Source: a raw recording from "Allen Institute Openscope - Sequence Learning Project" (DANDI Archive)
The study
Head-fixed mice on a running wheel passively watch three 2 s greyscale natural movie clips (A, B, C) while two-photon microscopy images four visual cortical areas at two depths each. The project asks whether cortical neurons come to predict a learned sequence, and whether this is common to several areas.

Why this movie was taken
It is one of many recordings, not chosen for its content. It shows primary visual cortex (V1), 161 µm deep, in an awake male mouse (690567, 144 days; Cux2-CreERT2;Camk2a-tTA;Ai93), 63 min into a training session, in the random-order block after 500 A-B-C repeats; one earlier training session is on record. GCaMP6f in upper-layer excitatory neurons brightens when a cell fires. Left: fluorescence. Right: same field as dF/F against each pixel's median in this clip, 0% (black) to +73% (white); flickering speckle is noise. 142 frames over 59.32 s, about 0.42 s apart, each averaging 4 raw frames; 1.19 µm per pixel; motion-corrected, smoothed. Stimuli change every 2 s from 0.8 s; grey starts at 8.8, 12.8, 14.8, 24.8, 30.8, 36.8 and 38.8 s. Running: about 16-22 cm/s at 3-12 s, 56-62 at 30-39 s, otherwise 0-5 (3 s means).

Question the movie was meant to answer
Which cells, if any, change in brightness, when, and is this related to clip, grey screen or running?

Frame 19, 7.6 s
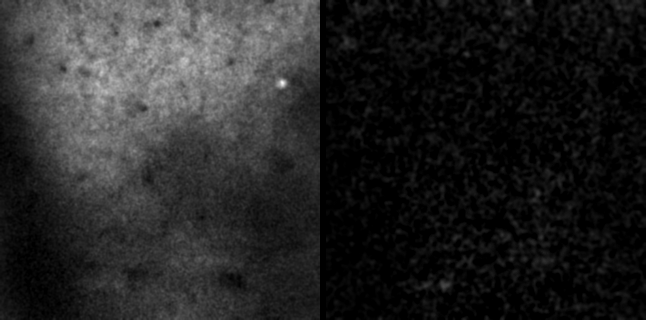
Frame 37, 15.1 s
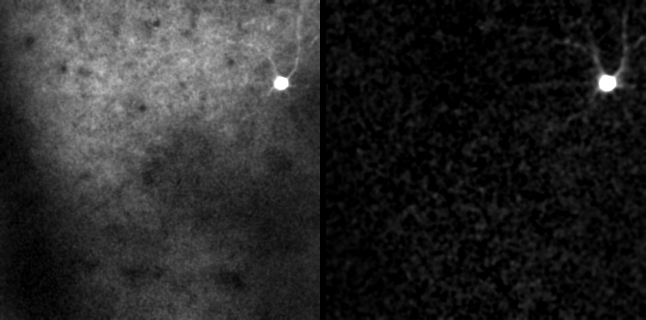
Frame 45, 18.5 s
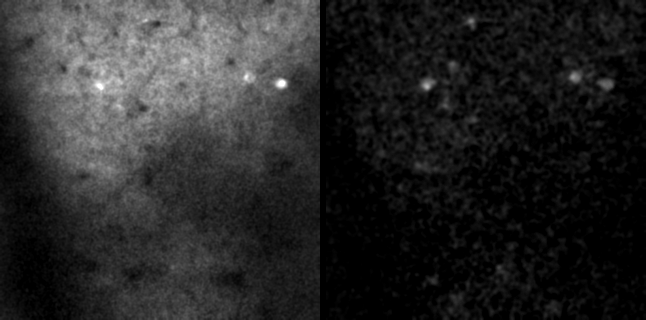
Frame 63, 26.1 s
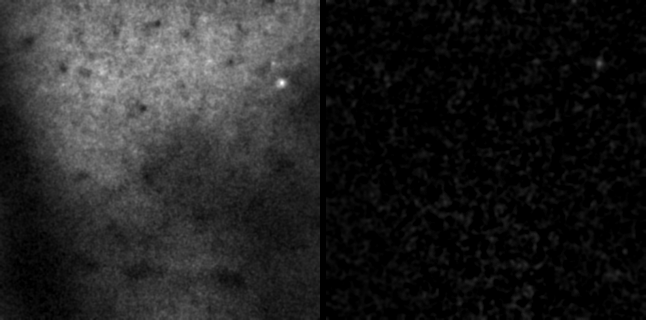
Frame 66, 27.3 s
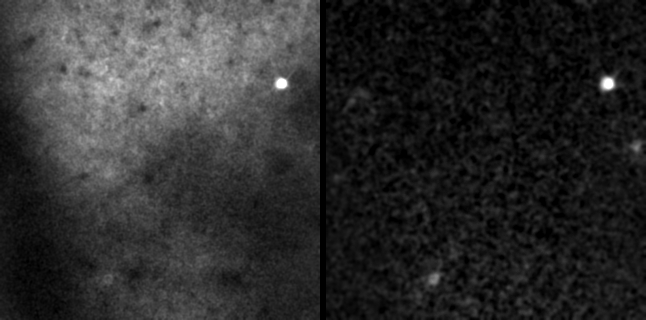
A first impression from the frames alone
A cell that answers early C also lights late in B, the clip that preceded C during training. Seen: a soma at one position lights early in C (3.4, 41.2 and 59.3 s, about 0.4-0.6 s in). The spot at 28.2 s, which note 6 treated as another cell, falls at the same position, and a weaker one is there at 20.2 s; both are about 1.4 s into B. Known: the mouse had just seen 500 A-B-C repeats, so late B used to predict C. Inference: the cell may have two preferred scenes, or part of its C response may have moved forward into late B as anticipation. Shared visual features are the simpler explanation, and two late-B events, one very weak, are few.

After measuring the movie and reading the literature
One neuron answers two clips, unequally across days
One spot the size of a nerve cell in a mouse's visual cortex lit up at two fixed moments, late in clip B and early in clip C, on one day, but clearly only late in B three days earlier, so its late-B signal does not look like a clip C response that learning had moved earlier.

What the claim most needs could not be tested: there is no pre-training movie of this mouse, no full-session trace, no depth stack and no clip images. What follows concerns one cell in three one-minute excerpts.

The first reader saw a soma light early in clip C and, at the same place, late in clip B, and asked whether part of the C response had moved forward by training. The double response is real. On day 144 the cell passed 3 SD in 6 of 8 early-C and 2 of 5 late-B presentations, and in none of the other clip or grey halves. Shuffles and 1,123 sham regions exclude noise, and the two footprints correlate at 0.89-0.91 with centroids within 1 px.

The same field was filmed on days 141 and 145 (registration 0.94-0.95). Late B was there on both, though on few trials (3 of 10 and 2 of 10 above 3 SD). Early C was not: 0 of 8 and 0 of 10. The difference for early C survives three ROI sizes and a restriction to still trials: 6.0-19.3% in all 6 on day 144, at most 1.2% in all 4 on day 141 (p 0.0095). All 10 other cells scored on both days kept their best clip half, so labels and alignment carry over.

This order, late B first and early C later, is not what a C response creeping into B would give, and the larger late-B signal of day 144 was already falling before B ended. It does not exclude anticipation, because day 141 also followed 500 repeats.

Several results limit the claim. Late B did not change from day 141 to 144 (p 0.68), so this is a gain of early C on one day, not a switch. The cell was picked for its day 144 responses. One other tracked cell also changed gain, and 4 of 66 window tests passed p 0.05 where about 3 are expected. Early C was marginal again on day 145, which speaks against a lasting learned response. A second cell a few um away in depth is not excluded, since single-plane imaging cannot separate stacked cells. Frame averaging limits timing to about 0.4 s but cannot create the clip locking; the short excerpts could exaggerate the day difference.

The best reading is two visual episodes with separately varying gain, about 70%. The cause is untested. Xia et al. describe just this in mouse V1, and Marks and Goard describe response peaks that come and go independently between sessions. What is left as new is a single example over days, with separate short clips in a trained order. The full-session trace with the pre-training session would decide it.

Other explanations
1. Anticipation, part of the C response moved forward into late B: about 5%. For: B preceded C in 500 repeats. Against: late B was present on day 141 with early C at most marginal, and the late-B signal is falling before B ends. Not excluded: day 141 also followed 500 repeats.
2. Two stacked cells, or a depth change revealing a second one: about 15%. For: early C is clear in only one of three sessions (nominal 161 vs 157 um). Against: same-day footprints match within 1 px; image correlation between days is 0.951-0.964 even away from the target; frames with C and B events match the session images equally well. A shift of a few um is not excluded.
3. Running or arousal: about 6%. For: the clearest failure on day 144 (6.8 s) came in running, and day 145 had no running. Against: C at 2.8 s responded in a 3 s bin averaging 18 cm/s, and the day difference remains in still trials. Pupil or arousal was not available.
4. Ordered context suppresses C on day 145: about 2%. Day 144 C after B was not suppressed (19.3, 6.0, 16.9%). It cannot explain day 141.
5. Noise, neighbour or halo of the bright cell: under 2%.

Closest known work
Nearest: PMC8397750 (opened; Xia 2021). Mouse V1 neurons usually have several movie episodes, stable in time and unstable in gain across weeks, and episodes of one neuron vary differently. Same: two fixed-time episodes with gains that differ by session. Differs: repeated single movie, weekly sessions, GCaMP6s, no trained order.
PMC8397766 (opened; Marks and Goard 2021): independent emergence and disappearance of individual response peaks between sessions, sometimes sudden. Differs: a 30 s continuous movie, weekly sessions, no sequence training.
PMC10849505 (passages opened): after V1 sequence training, raised activity at the time of an omitted element; ramping before the next sequence was present at baseline and did not change with training. Differs: multi-day element sequences, populations rather than this dual response.
PMC4617602 (abstract only): human temporal-lobe neurons fire earlier with sequence learning, the pattern proposed here. PMC13496207 (abstract only): ramping in passive mice not predictive.
Left as new: only one example, over 1-3 days, with short separate clips and a trained order.

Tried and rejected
Rejected: the neighbour at (310,145) as source; noise, by sham ROIs and shuffles; a ramp to C; running alone, since the day difference holds in still trials; ROI size as cause; B-before-C suppression on day 144.
Not supported, so not claimed: a switch of preference (late B unchanged 141 to 144, p 0.68; late B vs early C on day 144, p 0.13); a general late-B plus early-C pairing (1 such cell among the responsive cells of five movies); uniqueness of the change (another cell changed gain, and over 66 window tests in 11 cells about 3 would pass p 0.05 by chance; 4 did).
Could not be run: pre-training session, full-session average, depth matching, receptive-field comparison of the two scenes.
Data processing: averaging 4 raw frames and smoothing blur timing to about 0.4 s and cannot create a clip-locked soma. Cropping, rescaling and small registration errors are shared by the 10 stable cells. Excerpting 59 s could exaggerate a day difference, with 5-10 trials per clip; a fixed imaging plane could mix cells stacked in depth. The display baseline is each clip's own median, and was recomputed with a local ring; fluorescence baseline was similar across days (2,674, 2,361 and 2,579 raw units).

